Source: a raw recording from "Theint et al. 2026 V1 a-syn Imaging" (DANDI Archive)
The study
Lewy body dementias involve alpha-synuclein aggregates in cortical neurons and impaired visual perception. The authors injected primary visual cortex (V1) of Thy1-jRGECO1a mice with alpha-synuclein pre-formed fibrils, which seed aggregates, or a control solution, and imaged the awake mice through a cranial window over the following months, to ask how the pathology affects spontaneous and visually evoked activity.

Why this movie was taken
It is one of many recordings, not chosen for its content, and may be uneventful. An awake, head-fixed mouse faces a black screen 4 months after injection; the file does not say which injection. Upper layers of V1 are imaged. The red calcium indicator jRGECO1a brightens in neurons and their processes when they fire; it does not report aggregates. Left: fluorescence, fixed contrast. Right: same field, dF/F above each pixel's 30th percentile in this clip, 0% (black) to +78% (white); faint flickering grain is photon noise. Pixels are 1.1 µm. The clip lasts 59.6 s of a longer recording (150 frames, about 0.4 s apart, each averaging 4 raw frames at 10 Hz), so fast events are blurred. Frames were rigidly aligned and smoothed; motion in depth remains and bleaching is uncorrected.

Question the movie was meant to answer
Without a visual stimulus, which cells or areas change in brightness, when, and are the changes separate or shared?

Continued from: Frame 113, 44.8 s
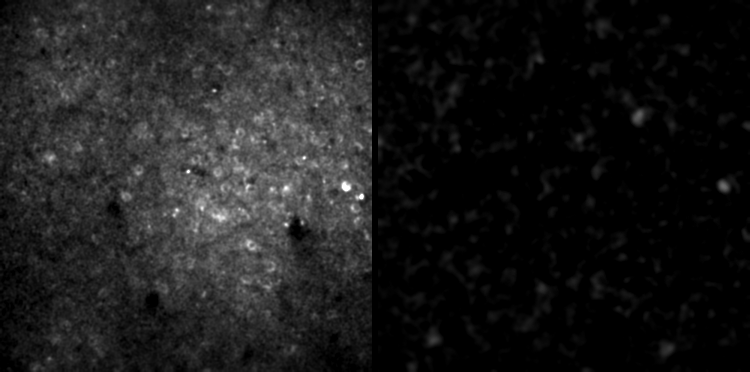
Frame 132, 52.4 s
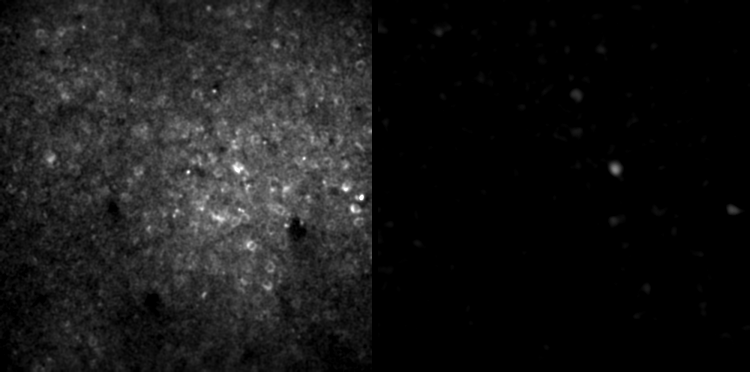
Neurons show the clip's most concentrated local firing, then return to a sparser relay. At 45.2 s about a dozen separated somata rise together over almost flat neuropil, including lower-right and right-edge cells. The fine structure changes most at this moment, and more standing rings than usual dim, mainly in the lower left, so movement may contribute. Two neighbouring lower-right neurons are firmer: their outlines are visible at 44.4 s, both peak at 45.6 s, rise again at 46.8 s and remain dim rings at 47.2 s. A third spot nearby lights up for one frame without a ring.

Firing then appears on the left. A far upper-left soma is high at 46.0 and 46.4 s, and at 46.8 s a soma at the far left edge gives the strongest response here, more than doubling its fluorescence before falling through 47.2 and 47.6 s. Its faint outline remains, and it fires again at 49.6 s, when an upper-right soma also peaks, so real repeated bursts are likely.

The neuron just right of centre fires at 48.4, 50.4 to 50.8 and 52.4 s. The neuropil is low at 50.0 s, rises at 50.8 to 51.2 s and collapses at 51.6 s; its pattern shifts there, so movement may again contribute.

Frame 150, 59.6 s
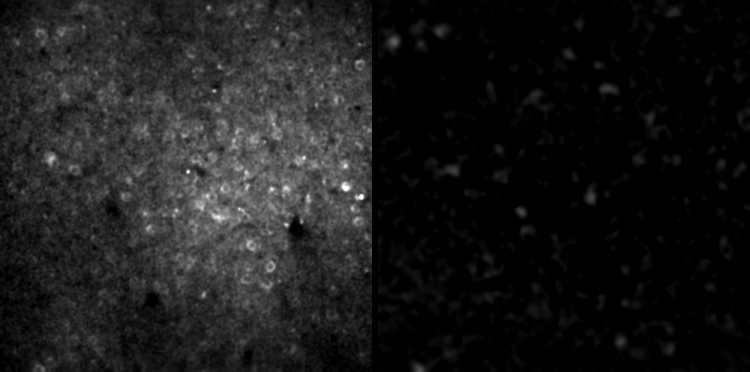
Neurons keep firing in changing, scattered sets and end the clip quiet. The neuron just right of centre stays raised from 52.4 through 53.6 s, declines at 54.0 s and is near baseline by 54.4 s with its outline still visible at 54.8 s, so it probably spiked repeatedly before its calcium cleared. An upper-middle soma is weakly raised at 53.2 s, responds very strongly at 53.6 s and falls to a dim outline at 54.0 s, a short burst.

The neuropil rises modestly in the upper and left field from 54.8 s. By 56.0 s several separated somata are high together, including a far upper-left neuron that had also been up at 54.8 s, and the strongest are down by 56.4 s, when an upper-right soma takes over. Standing rings and vessels stay sharp, so shared input is plausible for this group.

A soma above and right of centre, a repeat responder, peaks at 58.0 s, is still raised at 58.4 s and is near baseline by 58.8 s, fitting a brief burst. The field is nearly silent at 59.2 and 59.6 s.

Across the clip, separate firing of many cells is clear, on top of neuropil changes shared by most of the field.

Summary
Upper-layer V1 neurons stayed active without a visual stimulus, mostly firing in a changing relay of brief responses, over a neuropil signal that rose and fell across most of the field. When a neuron spikes, calcium enters faster than it is cleared, so its jRGECO1a signal rises and then usually falls within a frame or two; in these mice the indicator's half-decay is about 0.1 to 0.2 s (PMC6181368). The strongest responses about doubled a soma's fluorescence: an upper-middle neuron (4.8 s), a far upper-left one (9.2 s, again at 15.6 s), one beside a lower-left vessel (15.2 and 44.0 s) and one at the far left edge (46.8 s, weaker at 49.6 s). Their faint rings mostly remain visible when quiet, so these are bursts rather than cells moving into focus. An upper-right-edge neuron responded in about nine bouts. The neuropil was high at the start and at 8.8 to 9.6, 11.6, 17.6, 23.6 to 24.8 and 44.4 s, and low at 10.8, 22.4, 28.8 and 44.8 s. Persistent rings, lysosome-like puncta and vessel edges kept nearly constant sharpness and the puncta did not brighten with the field, so movement in depth explains little of these changes, except perhaps at 45.2 and 51.6 s. Mean fluorescence also fell by about 10% from the first 4 s to the last 4 s, probably at least partly through bleaching.

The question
The movie answers much of this. Scattered neurons change at different times: of about 130 sites that rose by a third above their surroundings, roughly 75 did so once and 34 at least three times. A shared component exists as well. The neuropil rises and falls together in all parts of the field (correlation 0.73 to 0.95 between regions), and more somata are active when it is high. This fits the coherent neuropil reported in V1 (PMC5519560) and suggests shared synaptic and axonal input, possibly tied to arousal or movement, which the clip does not report. Sharing is not strict: activity ended earlier in the upper left at 10.4 s and recovered first in the upper field at 26.0 s. A group of somata at 37.6 s fired with almost no neuropil rise, as did the 45.2 s group, where movement may contribute. The clip cannot link any of this to alpha-synuclein, since the injection is unknown and there is no known control for comparison.

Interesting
1. A minority of neurons, including the upper-right-edge neuron, the vessel-side neuron and several around and above the centre, fire repeatedly while most active sites respond once. They could be intrinsically excitable, strongly driven or tied to behaviour. I am fairly sure of the repeated activity, but not of its cause. Following them through the longer recording with pupil and running data, then making targeted electrical recordings, would test this.

2. Two neighbouring lower-right neurons peak together at 45.6 s and rise again together at 46.8 s, so they may share local input or connections. Confidence is low, because two close events could be chance and some movement is possible at 45.2 s. Neuropil-corrected correlations against time-shuffled data, with a calcium-independent marker to track depth, would test whether they recur.

3. One right-edge soma stays bright and filled, without a clear dark nucleus, from 0.0 to 59.6 s. Lysosomal indicator, which is known in these mice, is a likely contributor; nuclear filling was not seen in the published lines (PMC6181368). Sustained high calcium, poor health or out-of-focus light are also possible. I am confident that it persists, but not why. A depth stack, nuclear and lysosomal labels and repeat sessions could separate these.

